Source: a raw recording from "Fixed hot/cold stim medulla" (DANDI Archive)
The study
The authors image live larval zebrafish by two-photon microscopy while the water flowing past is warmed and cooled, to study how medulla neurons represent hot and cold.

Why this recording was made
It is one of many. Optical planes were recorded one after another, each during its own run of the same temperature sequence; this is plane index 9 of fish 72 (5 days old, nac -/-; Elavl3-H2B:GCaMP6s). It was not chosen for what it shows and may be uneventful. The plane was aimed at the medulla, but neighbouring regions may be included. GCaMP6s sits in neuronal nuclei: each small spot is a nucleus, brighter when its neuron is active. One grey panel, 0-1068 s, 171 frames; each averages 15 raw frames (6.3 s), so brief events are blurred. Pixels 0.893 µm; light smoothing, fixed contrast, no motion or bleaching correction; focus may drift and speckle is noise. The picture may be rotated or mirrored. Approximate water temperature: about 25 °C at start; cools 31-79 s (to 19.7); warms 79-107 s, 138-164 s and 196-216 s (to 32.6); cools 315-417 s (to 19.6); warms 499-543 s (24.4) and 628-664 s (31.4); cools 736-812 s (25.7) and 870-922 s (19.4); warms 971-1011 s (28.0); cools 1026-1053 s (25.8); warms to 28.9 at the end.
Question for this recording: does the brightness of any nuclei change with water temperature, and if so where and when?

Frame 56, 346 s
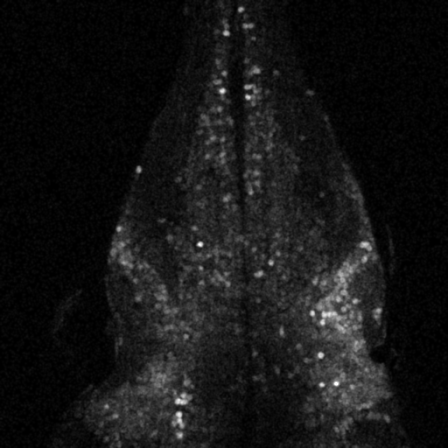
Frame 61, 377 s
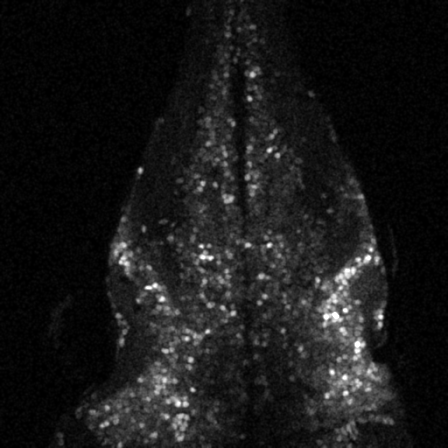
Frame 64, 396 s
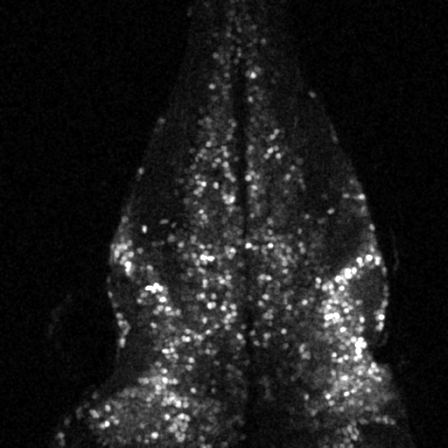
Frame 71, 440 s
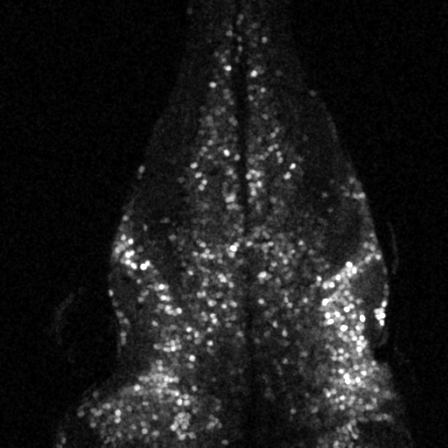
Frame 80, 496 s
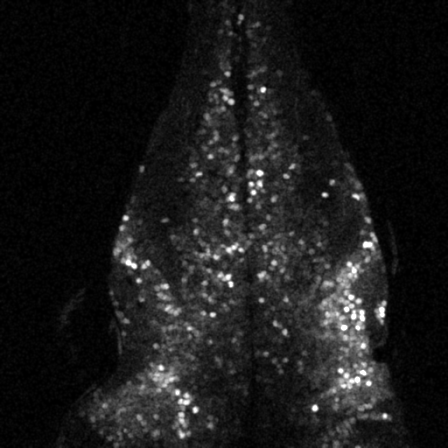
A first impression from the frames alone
A small, roughly bilateral rostral group is active in both hot holds, a candidate sustained or delayed heat signal. Seen: the stronger-side pair is conspicuous at 239 s. Bright nuclei remain at nearly the same place at 270, 302, 333 and 346 s, and an elongated pair returns there at 697, 729 and 760 s. The opposite chain is bright at 270 s and again at 729 s with much the same layout, 54 and 65 s after warming stopped. Neither stands out at 578-609 s in mild water. The notes treated the chain as spontaneous activity at 729 s and did not link it to the first hot hold. Inference: these may be late heat or heat-arousal neurons that outlast the heat ramps and persist into early cooling.

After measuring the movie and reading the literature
Few hindbrain neurons stay active through hot holds
In one young zebrafish, two traced nuclei, one on each side near the front of the imaged field, light up in both long hot periods, stay lit into early cooling and then go dark, while a chain of nuclei beside the left one flashes in bursts instead; drift of the focal plane with temperature is only partly ruled out.

The decisive test, tracking depth during heating, cannot be run on these single-plane movies, and the substitute is only partly passed. The picture slides sideways with water temperature (r = 0.98 at about 12 s lag), so hot frames may show a slightly different slice. With the cells masked, only 9 of 132 hot-frame tests find a mild frame that matches at least as well as the other hot hold does. All nine come from hold 2, none of 80 from hold 1, and in all nine the cell is bright when hot and dark when mild.

With that limit, part of the observation stands. Two traced nuclei, one per side, brighten in 2 of 2 hot holds and are near zero in mild and cold water. Plane 8, recorded in a separate run of the same fish, shows both at the same pixels with the same pattern; these are probably the same neurons, so this is a repeat, not a second animal. The right 'pair' is mainly one lasting nucleus: its touching partner fades within the first hold.

The 'opposite chain' is not the mirror of that pair. Its 4 of 4 traced nuclei burst together, and 2 of 4 are as active or more active in cold. The matching frames at 270 and 729 s caught bursts. Their 19 s spacing comes from four bursts in one hold and is not repeated in plane 8. A further column prefers cooling and cold.

Timing is slow. Temperature passed through a threshold and a 20-45 s low-pass explains 4 of 4 traces (R2 0.87-0.97), better than a 12 s lag does (0.64-0.83). Lasting into cooling therefore needs no memory. Whether the slowness is neural is untested: depth, water, tissue and the nuclear indicator can all add delay. The hold 1 right-cell onset differs between planes (232 versus 258 s), as drift would predict, but the left-cell and hold 2 onsets do not.

Averaging 15 raw frames could alias bursts and blur onsets, but would not create holds lasting a minute or more. Fixed contrast cannot produce heat-only spots. Uncorrected motion in depth remains the one processing-related cause that could.

Spots passing the same heat criterion appear in 5 of 5 other movies, including two other fish, without depth control, so the response class looks ordinary here. The nearest opened paper, PMC12963418, only cites heat processing in the anterior hindbrain. What is left as new is where these two cells sit and how they behave in one fish; their identity, cause and role are untested.

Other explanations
1. Depth drift brings bright nuclei into the plane in heat. For: drift follows temperature (r=0.98); hot frames resemble the other hot hold more than any mild frame in 123 of 132 tests (medians 0.74-0.85 versus 0.46-0.69), though other heat-active cells may inflate hot-hot similarity; main right onset in hold 1 precedes plane 8 (232 versus 258 s). Against: 9 of 9 matched mild frames dark; both planes light up despite different depths; the onset lag between planes is absent for the left cell (220 and 220 s; 691 and 697 s) and for the right in hold 2 (710 and 704 s). About 20% as the full account; likely shapes amplitude and timing.
2. One bilateral late-heat group including the chain. Against: 4 of 4 chain nuclei burst together and 2 of 4 prefer or equal cold; about 5%.
3. Movement or arousal state during heat. No behaviour recorded, so untestable; about 25%, compatible with a heat-driven response.
4. Locus coeruleus. Bilateral and about 54-64 µm from the midline by pixels; no marker. About 10%.
5. Chance activity. Unlikely given two holds and two runs; below 5%, although the shift test is weak.

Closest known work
Nearest opened: PMC12963418 (keyword passages), a visual study that cites heat processing in the anterior hindbrain and adjacent regions (Lin et al. 2020, PMC7299501, not opened). Same: larval zebrafish, heat, broadly the same region. Differs: no long heat holds or per-cell heat traces in the passages read. Left as new: the placement and time course of these two cells, in one fish.
PMC10545542 (opened): locates the locomotor region medial and dorsal to the locus coeruleus; anatomical lead only.
PMC13121368 (opened): acoustic activity mapping; cites preoptic temperature work.
PMC12393609 (opened): catecholamine ablation; no heat holds in passages read.
PMC6078859, PMC6763370, PMC4669073, PMC10849091: tried, not in the open collection. From memory, sustained and transient heat cells are described in larval hindbrain; unchecked lead.

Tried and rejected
Structural PCA as depth index: contaminated by activity. Chain as mirror of the right pair: rejected by bursts. A fixed 19 s rhythm: not repeated in plane 8. A 30-31 °C threshold with memory: replaced by a low-pass fit. The loose claim that mild frames match the hot depth as well as mild frames match each other: withdrawn; it holds for few frames and not for the main left cell. Absence at 1011-1026 s (28 °C) is uninformative, as those frames match ON frames poorly (r 0.36-0.65). Circular shifts: weak with two hot epochs. The group in planes 12, 1 and other fish: no confident match.

